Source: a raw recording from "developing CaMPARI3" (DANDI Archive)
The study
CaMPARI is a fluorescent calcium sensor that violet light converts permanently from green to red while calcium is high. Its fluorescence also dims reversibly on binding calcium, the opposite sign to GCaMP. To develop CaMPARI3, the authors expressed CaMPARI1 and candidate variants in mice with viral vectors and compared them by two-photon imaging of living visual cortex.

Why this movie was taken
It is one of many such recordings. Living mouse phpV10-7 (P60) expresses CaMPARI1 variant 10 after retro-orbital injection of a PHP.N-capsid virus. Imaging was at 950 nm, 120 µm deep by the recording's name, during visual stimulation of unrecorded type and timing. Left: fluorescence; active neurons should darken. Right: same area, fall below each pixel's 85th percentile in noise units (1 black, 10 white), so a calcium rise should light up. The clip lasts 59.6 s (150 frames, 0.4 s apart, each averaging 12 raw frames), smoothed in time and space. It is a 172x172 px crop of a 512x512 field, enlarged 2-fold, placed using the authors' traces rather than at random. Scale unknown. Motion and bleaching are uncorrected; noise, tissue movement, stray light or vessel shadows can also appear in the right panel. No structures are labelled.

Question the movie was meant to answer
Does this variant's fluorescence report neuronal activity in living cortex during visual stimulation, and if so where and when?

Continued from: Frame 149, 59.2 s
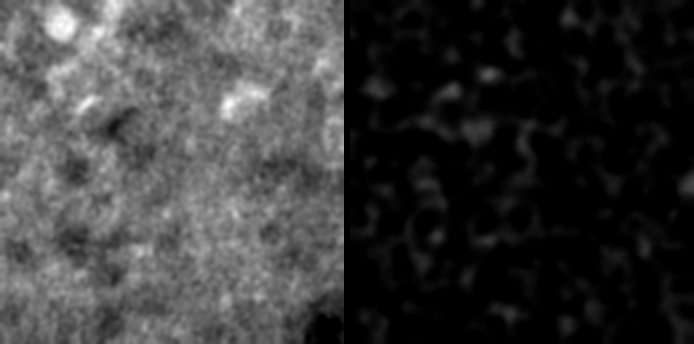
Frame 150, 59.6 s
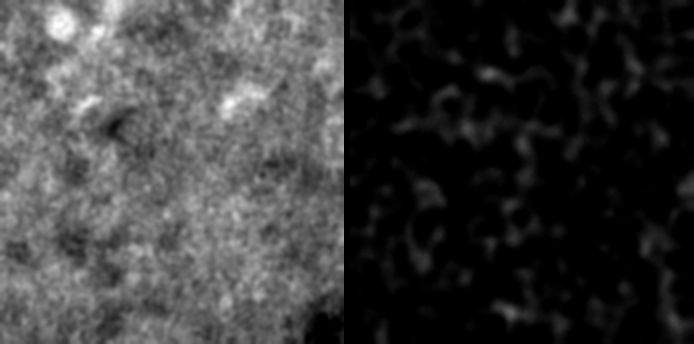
The superficial cortex does not change detectably in this last 0.4 s, and no soma fires. The rim-shaped neuron keeps its bright arc, only slightly thinner, and the compact soma stays bright, so calcium in both is probably low. The neuropil falls remain sparse and weak. They shift and regroup rather than build, as noise or slight tissue movement would make them do, although weak synaptic input cannot be excluded.

A faint loop of falls in the lower neuropil, already present at 59.2 s, persists near a dark patch. A dim soma's cytoplasmic shell could give this shape, but no labelled cell outline appears there, so the edge of a vessel or unlabelled cell is at least as likely.

The recording ends with the reversible dimming at 28.4 s as its one strong candidate for activity. A repeat of that response, locked to known stimuli and without a focus change, would be needed to show that this variant reports vision.

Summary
Neurons in superficial visual cortex carry virus-delivered CaMPARI variant 10, which is bright at rest. Firing admits calcium, which dims the sensor until pumps and exchangers clear it. Two cells stand out: a compact soma and a rim-shaped soma with a darker, probably nuclear, centre. Both sit in mottled neuropil, with dark patches that are probably vessels or unlabelled cells.

No soma clearly responds before 28 s; a roundish neuropil fall at 15.2 s is no deeper than ordinary fluctuation. The rim-shaped neuron then dims sharply from 28.0 s, losing nearly half its brightness above its surroundings by 28.8 s. It regains about 60% of that loss by 30.0 s and all of it by about 31.2 s. This fits a brief burst of firing. The whole field also dips by 1–3% and recovers throughout the clip, from 6 s onward and deepest at 28.4 s, over a slow decline of nearly 2% that makes later dips look stronger. By 59.6 s falls are sparse and both somata are bright.

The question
The movie answers only partly. One event supports activity reporting: the rim-shaped soma dims reversibly at 28.0–31.2 s, over almost its whole outline, while the compact soma stays bright. A fine strand sharpened at the same time, so focus may have shifted, but it was as sharp at 26.4–26.8 s and 41.6–42.4 s with the soma bright, and the rest of the field looked no more altered than usual. A soma in a recording 20 µm deeper in the same mouse, and a cell-sized site in another variant's recording, dim with a similar compact shape and recover within seconds. I am fairly confident this is calcium, not certain: the event never repeats, and the clip was chosen for its clearest dip. A fall about half as deep over the same cell at 43.2–44.4 s better fits a changed slice. Without stimulus timing, no dimming can be called visual. Few responses may mean quiet cells, low sensitivity or an unsuitable depth; the movie cannot separate these. Elsewhere, only some neurons expressing CaMPARI1 dim during drifting gratings (PMC9871923).

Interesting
First, the field dims weakly and reversibly as a whole, near 6, 14, 28–31, 37, 41–43, 47–52 and 58 s. Synaptic input is possible, since neuropil activity in mouse visual cortex is coherent over at least 200 µm (PMC5519560). Blood volume is a real rival: activity-independent GFP there changes by about 1% at locomotion onset and also falls with visual stimuli (PMC12119086). Uniform light loss does not fit the deepest dip, when the compact soma did not darken. A calcium-insensitive fluorophore and a labelled plasma dye, imaged together, would test this.

Second, the curved segment and neighbouring dark patches reshape together, and the segment repeatedly loses and regains about a quarter of its brightness, as near 48, 53–54 and 58 s. Slow vessel diameter changes could be displacing a cell edge or process; dendritic calcium is possible. I am fairly sure about reshaping, unsure about its cause. Plasma labelling, with motion, breathing and heartbeat records, would separate vasomotion from whole-brain movement.

Third, the compact soma varies by only a few percent, while the rim-shaped neuron dims strongly once. It could be a silent neuron, another cell type, or one whose heavy sensor load buffers calcium. Confidence is low: one minute is short. Volumetric imaging, a drug that provokes firing and later cell-type staining would help.

